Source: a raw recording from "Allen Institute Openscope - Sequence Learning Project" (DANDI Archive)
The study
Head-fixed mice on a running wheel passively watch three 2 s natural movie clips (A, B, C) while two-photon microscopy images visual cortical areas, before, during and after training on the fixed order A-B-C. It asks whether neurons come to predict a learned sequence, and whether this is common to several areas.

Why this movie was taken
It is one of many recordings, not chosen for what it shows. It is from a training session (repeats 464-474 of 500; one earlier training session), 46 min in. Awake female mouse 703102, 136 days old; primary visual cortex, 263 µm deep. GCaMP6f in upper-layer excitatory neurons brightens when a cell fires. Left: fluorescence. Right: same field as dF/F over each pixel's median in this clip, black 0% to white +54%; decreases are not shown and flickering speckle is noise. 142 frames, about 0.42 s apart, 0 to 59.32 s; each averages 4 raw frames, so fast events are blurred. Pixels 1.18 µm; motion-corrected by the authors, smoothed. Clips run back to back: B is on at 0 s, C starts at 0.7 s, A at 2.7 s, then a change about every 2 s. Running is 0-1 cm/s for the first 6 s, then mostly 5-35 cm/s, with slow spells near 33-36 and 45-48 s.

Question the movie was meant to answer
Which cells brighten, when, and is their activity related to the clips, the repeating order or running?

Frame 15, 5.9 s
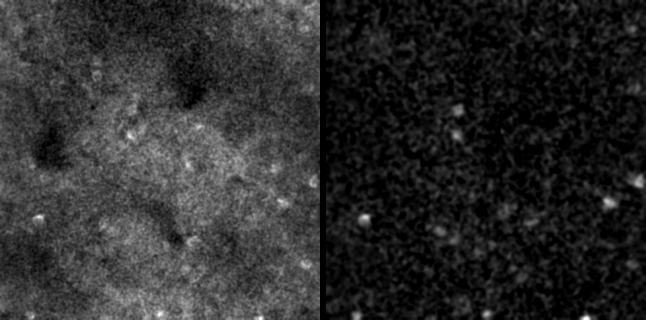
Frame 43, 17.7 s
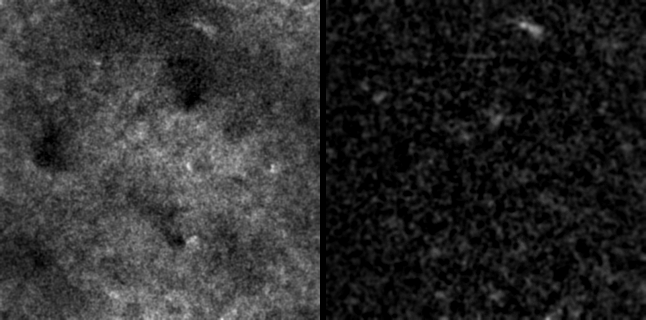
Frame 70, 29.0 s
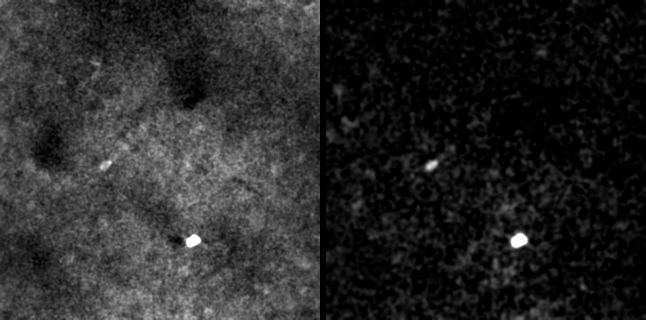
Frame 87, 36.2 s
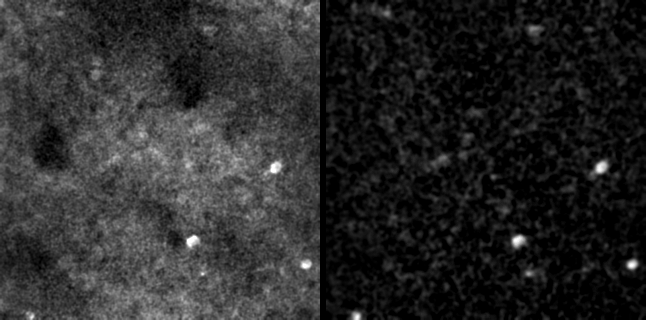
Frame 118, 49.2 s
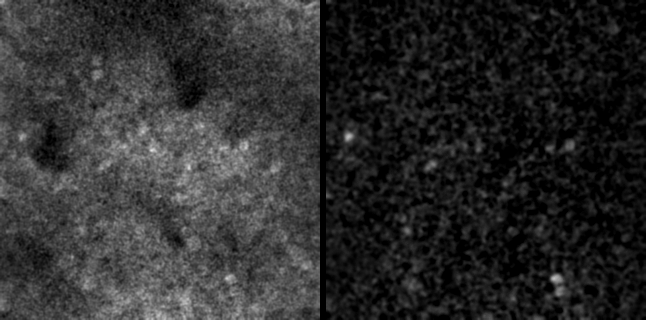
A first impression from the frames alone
One neuron fires at the same late moment of clip C on nine successive repeats while most of its neighbours change. The notes record it 1.4-1.8 s into every C from 8.4 to 56.4 s, across slow and fast running, missing only the first C. Most other cells active in C change from repeat to repeat. After about 470 repeats, this reliability suggests strong drive by one movie feature with little adaptation. Inference: a receptive field matched to a late-C feature. In the summary, the matching soma also fired late in C in a random-order session, which argues against sequence prediction.

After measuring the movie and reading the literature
One visual neuron reliably marks one clip moment
One neuron in a mouse's visual cortex lit up about 1.5 seconds into the same film clip on nine of ten repeats, and the apparently same cell did so on all seven showings in random order twelve days later, so learned order is not needed to make it fire.

What could not be tested comes first: the clip frames, eye position, raw 10 Hz traces and early or pre-training repeats were unavailable, so the receptive-field match is inferred and 'little adaptation' is unsupported.

What is seen: one neuron left of the wedge-shaped vessel shadow brightens 1.5-1.8 s into nine of ten C clips (4.6-8.7 SD, mean peak 18.7%), and in none of ten A or ten B windows. The miss is the first C, when the mouse stood still. Of 105 active cells it stands alone here: the next best reaches five of ten, and scrambled timing never gave more than six of ten. Choosing its position on half of the clips predicts the other half. At frame 21 the brightest nearby spot is another neuron.

Could processing have made it? Averaging four raw frames blurs timing and hides jitter below 0.42 s, so 'the same moment' means within one frame. It cannot create locking to C. The traces use the fluorescence panel with neuropil subtracted, not the clipped dF/F panel. Shifts are under 0.3 px, and there are no repeated frames or saturation. The 59 s excerpt limits the claim to ten C clips.

I aligned two later recordings by anatomy alone. In random order, twelve days later, the predicted place fires at the same delay for seven of seven C clips above 3 SD (five or six of seven above the original 3.5 SD), after grey or after C, and not for A, B or grey. Only 0.03% of positions have seven of seven, though another cell also does. Local image similarity there is modest (0.45), so a wrong match remains possible. If the match is right, learned order is not needed. A change of tuning by training is untested.

In the intermediate training session the excess is significant on average but weak, three of ten above threshold, mean 6.1%. This goes against unvarying reliability. Timing is kept; gain is not. Rest alone does not explain it, because the random-order session was also at rest (13.9%). Running may raise the response, but the correlation depends on the measure.

The best reading is ordinary: a sparse V1 response to something late in clip C. The nearest work, PMC8397750, describes V1 movie episodes stable in time but unstable in gain over weeks; PMC8397766 and PMC10619982 add variable reliability and movie tuning at rest and while running. What remains new is one cell keeping its moment when order changes. No paper on this dataset was found.

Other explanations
1. Sequence prediction or a clock in the A-B-C cycle as the necessary cause: about 3%, and only if the cell match is wrong. Against: 7 of 7 in random order.
2. Anticipation of C's offset: about 2%. Every C lasts 2 s. There is no response late in A or B, but an offset signal specific to C cannot be separated from a late-C feature.
3. Motion, brightness, neuropil: under 1%.
4. Chance over cells and phases: under 1%, observed 0.90 against null maximum 0.60 and split-half confirmation.
5. Wrong cell matched across days: about 5%. For: local image correlation on day 148 is only 0.45, day 141 0.88, and at least one other cell, (197,129), also reaches 7 of 7 in random order. Against: position within 1-2 px and same latency.
6. Weak day-141 response: rest rather than running, focal plane, adaptation, order and ordinary gain change are all open. Rest alone is not enough, since day 148 was also at 0 cm/s with mean peak 13.9%.

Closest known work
Nearest: PMC8397750 (opened in passages), Nat Commun 2021, V1 excitatory cells, repeated natural movies over weeks. Same: sparse, precisely timed episodes, stable in time, unstable in gain. Differs: cells there usually have several episodes, and clip order was not the question. Left as new: only that this one cell keeps its moment when clip order goes from fixed to random, which a visual response predicts.
PMC8397766 (opened in passages), Nat Commun 2021: skewed reliability to movies and drift across sessions in V1. Differs: population analysis.
PMC10619982 (opened in passages), eLife 2023: most visual cells have movie-fields, tuning persists in immobile and running mice and largely survives scrambled frames. Differs: different recordings, more than five fields per visual cell.
PMC10849505 (opened in passages), preprint: V1 L2/3 responses become sparser with sequence training. Differs: not natural clips.
PMC7018721 (abstract only): few V1 neurons represent natural images reliably. Differs: static images.
PMC5030095 (abstract only): locomotion increases V1 pyramidal visual responses.

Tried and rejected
- The spot at (163,75), brightest at frame 21, as the reported cell: it does not follow C.
- Nearby positions (157,66) and (135,97): not late-C locked.
- The (53,98) cell as a second reliable one: about half of repeats. The late-C spot at (53,83) in random order is 15 px away and silent in the main movie.
- A firm running-gain claim: rho changes from 0.88 to 0.47 with the measure, and speed is known only in 3 s bins.
- A general fall in activity on day 141: comparison ROIs were selected in the main movie, so unfair.
- Uniqueness in random order: rejected, other positions have equal or stronger late-C contrast, and (197,129) also has 7 of 7.

